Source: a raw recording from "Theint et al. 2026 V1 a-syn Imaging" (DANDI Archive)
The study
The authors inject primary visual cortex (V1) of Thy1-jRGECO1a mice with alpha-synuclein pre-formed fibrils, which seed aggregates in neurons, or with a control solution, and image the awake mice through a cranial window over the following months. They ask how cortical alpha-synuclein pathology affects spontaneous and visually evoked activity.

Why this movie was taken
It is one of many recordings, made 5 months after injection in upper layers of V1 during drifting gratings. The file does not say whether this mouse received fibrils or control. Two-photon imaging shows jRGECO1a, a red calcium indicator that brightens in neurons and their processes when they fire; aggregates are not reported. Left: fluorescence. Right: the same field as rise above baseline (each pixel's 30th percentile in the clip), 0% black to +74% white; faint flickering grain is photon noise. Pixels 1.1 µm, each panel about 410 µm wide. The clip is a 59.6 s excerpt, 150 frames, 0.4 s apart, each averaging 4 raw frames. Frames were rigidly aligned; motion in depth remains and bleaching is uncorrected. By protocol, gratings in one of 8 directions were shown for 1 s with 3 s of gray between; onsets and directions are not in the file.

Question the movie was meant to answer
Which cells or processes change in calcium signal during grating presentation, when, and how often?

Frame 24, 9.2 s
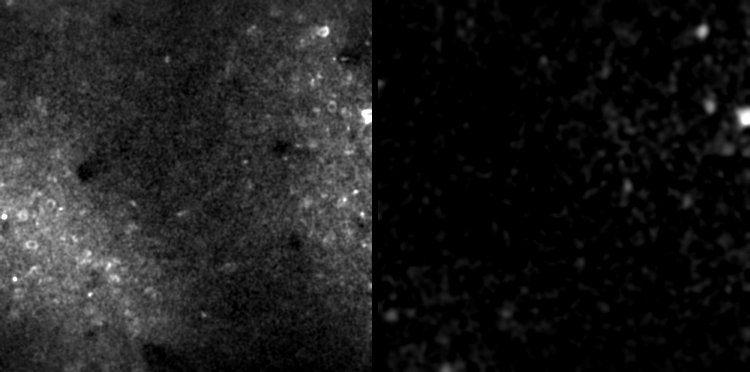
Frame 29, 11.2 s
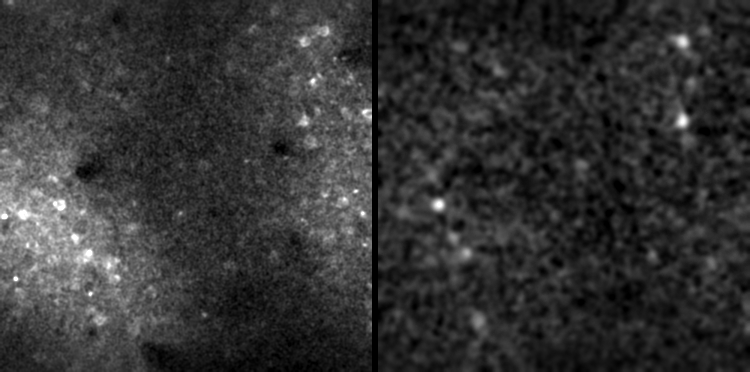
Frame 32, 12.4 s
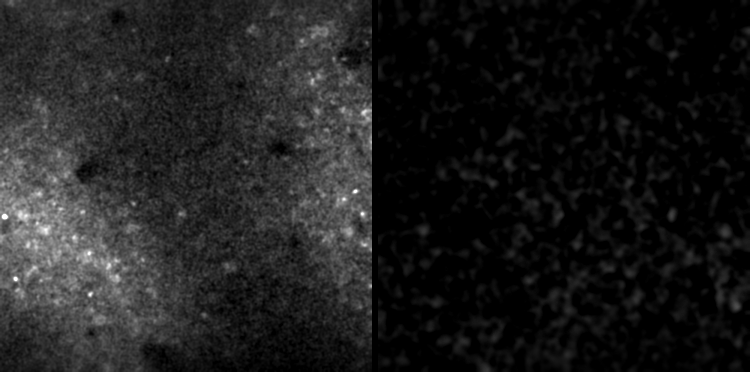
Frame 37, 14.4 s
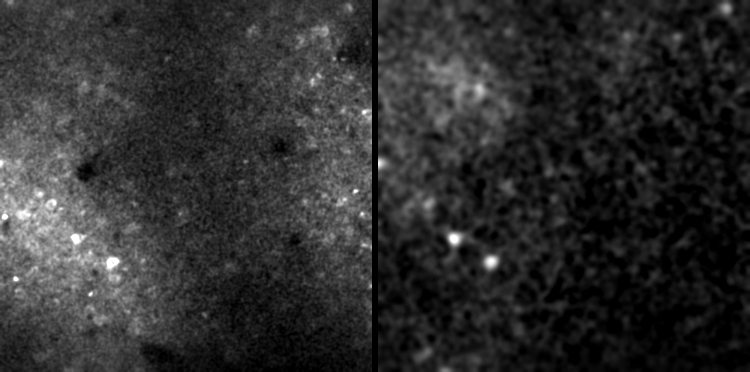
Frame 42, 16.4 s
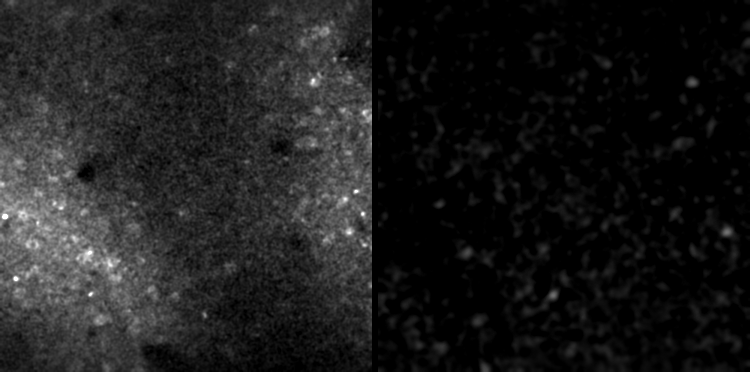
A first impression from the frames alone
Different lower-right cells each repeat after 32 s, as if a fixed eight-direction sequence could be read from them. Seen: the cell below the right-edge neuron is raised at 8.0-8.4 and 40.0-40.4 s, and again at 20.0-20.4 and 52.0-52.4 s, two pairs 32 s apart. The contact sheets suggest two more. A soma lower and further inward appears at the same spot at 23.6 and 56.0 s (reported active at 55.6 s), and a site nearer the edge at 11.6 and 44.0 s, weaker the second time and also weakly raised in other cycles. Eight directions at 4 s each take 32 s. Inference: direction-tuned cells under a repeating order. The first cell's two slots could be opposite directions of one orientation. The clip holds fewer than two full cycles, so chance matches among many sites are a real risk.

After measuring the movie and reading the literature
Some visual neurons repeat their firing after 32 seconds
In one recording of a mouse watching moving stripes, a handful of brain cells brightened at their own moments and did so again 32 seconds later, which suggests, but without the stimulus log does not prove, that the eight stripe directions came in a fixed repeating order.

The decisive check, the stimulus log or the rest of the 150 s recording, is not available, and 0 of 3 other grating movies clearly repeat the result. What follows concerns one clip holding fewer than two cycles.

V1 cells tuned to direction should fire only in slots with their preferred motion. If eight directions at 4 s each recur in a fixed order, each cell should repeat its slots after 32 s.

Several lower-right cells do. Cell A rises by 25-32% at 8, 20, 40 and 52 s and is otherwise quiet. A soma fires at 11.6, 23.6, 43.6 and 55.6 s, one pair more than the reader saw. A site nearer the edge fires about equally at 11.6 and 43.6 s, but its weaker rises elsewhere leave it unconvincing alone. The rhythmic edge cell's response sizes also repeat (r = 0.79 over six pairs; 0.46 with two more).

Beyond these, 12 of 170 sites were locked to the stimulus. Of 11 testable, 5 repeat a slot after 32 s, with 6 of 13 events repeating against 2.0 expected; at a looser threshold 9 of 16 sites do. The population match at 32 s survives correction for nine lags (p 0.004) and removal of the reader's cells (p 0.026), although strictly only 2 of 8 of those remaining repeat. Over all sites without selection, 44 s scored above 32 s, and a mis-phased selection showed nothing.

Whole-field brightness repeats at 32 s too. Regressing it out leaves the match (0.60, five sites, p 0.008), but removing the reader's cells as well leaves three or four sites (p 0.099, 0.035).

Could processing have produced it? No frames are duplicated. Averaging four raw frames gives 0.4 s bins and cannot create a 32 s period; a fixed per-pixel baseline cannot either (inference). The excerpt limits the test to 1.9 cycles, so chance is its main risk.

Reshuffling the second-cycle slots puts the true order first or second of 720 with all sites, favouring a fixed order over fresh shuffling per block. Against this, 408 is negative and 909 at 1 month unclear; 698 is suggestive. Spontaneous movies reached 0.27 at most, though with small p values.

Opposite directions for cell A are not established: its slots are three apart, and similarity is positive at three and five slots and negative at four. Direction identity is untested.

The paper could not be opened. The nearest paper opened, PMC8397766, used gratings in repeated order; PMC6448874 used pseudo-random order. This is ordinary tuning plus stimulus design, and says nothing about synuclein.

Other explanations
1. Order reshuffled in each block of eight, near-repeat by chance (about 12%). Against: true slot match ranks 1-2 of 720 with all sites, 2-3 in five of six settings without the reader's cells (11 with 3 sites). For: no clear repeat in 408 or 909 at 1 month, whose stimulus phase is, however, poorly determined; block boundaries here are unknown.
2. Chance among sites picked by eye (about 5%). Against: corrected p 0.004, and 0.026 without the reader's cells. For: the strict set without those cells has only 2 of 8 repeating; the same-mouse spontaneous movie gave p 0.002-0.015 at selected phases (r up to 0.27), so p values are generous.
3. Whole-field brightness or depth motion repeating at 32 s (about 3%). For: global autocorrelation 0.48 at 32 s, and only 3-4 sites remain when both it and the reader's cells are removed (p 0.099, 0.035). Against: 0.60 after regression; different cells use different slots.
4. Duplicated or spliced frames: excluded. 0 identical pairs; residual correlation of any pair at most 0.096, 0.04 at 32 s.

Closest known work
Nearest: PMC8397766 (opened, passages read): mouse V1 two-photon, 8 repeats of 12 grating directions presented in order, 2 s on, 4 s gray. Same: V1 cells under a known repeating sequence. Differs: GCaMP6s, 12 directions, order stated rather than inferred. What is left as new: only that this deposit's unlogged order looks periodic from the cells.
PMC6181368 (opened, passages read): Thy1-jRGECO1a V1 cells tuned to 8 grating directions, anesthetized; repeat in presentation order not addressed in the passages read.
PMC6448874 (opened, passages read): 8 directions, five repeats, pseudo-randomised order unique to each experiment; the alternative design is in use.
PMC9981605 (search abstract only, not opened): predictable versus random grating orders change V1 response gain.

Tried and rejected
- Unselected similarity by trial: p 0.064 here, 0.012 in 698, 0.035 in 909 at 1 month, 0.98 in 408; silent sites dominate, so not used as the main test.
- Phase from summed events: picked the wrong phase and no 32 s excess (p 0.81); replaced by the edge cell's phase. That choice was made after seeing the edge cell, independent of lag.
- First coordinate for the near-edge site landed on a neighbour firing at 27 and 34 s; corrected in a check.
- Other movies with phase chosen by the selection: 909 at 1 month r 0.08, p 0.044; same-mouse spontaneous r 0.10, p 0.039. Such small p values in spontaneous data show the permutation test is generous.
- Four-site sets in a check: 698 r 0.18, p 0.11; 408 r -0.09.
- Direction labels were not fitted: without a log they are not unique.

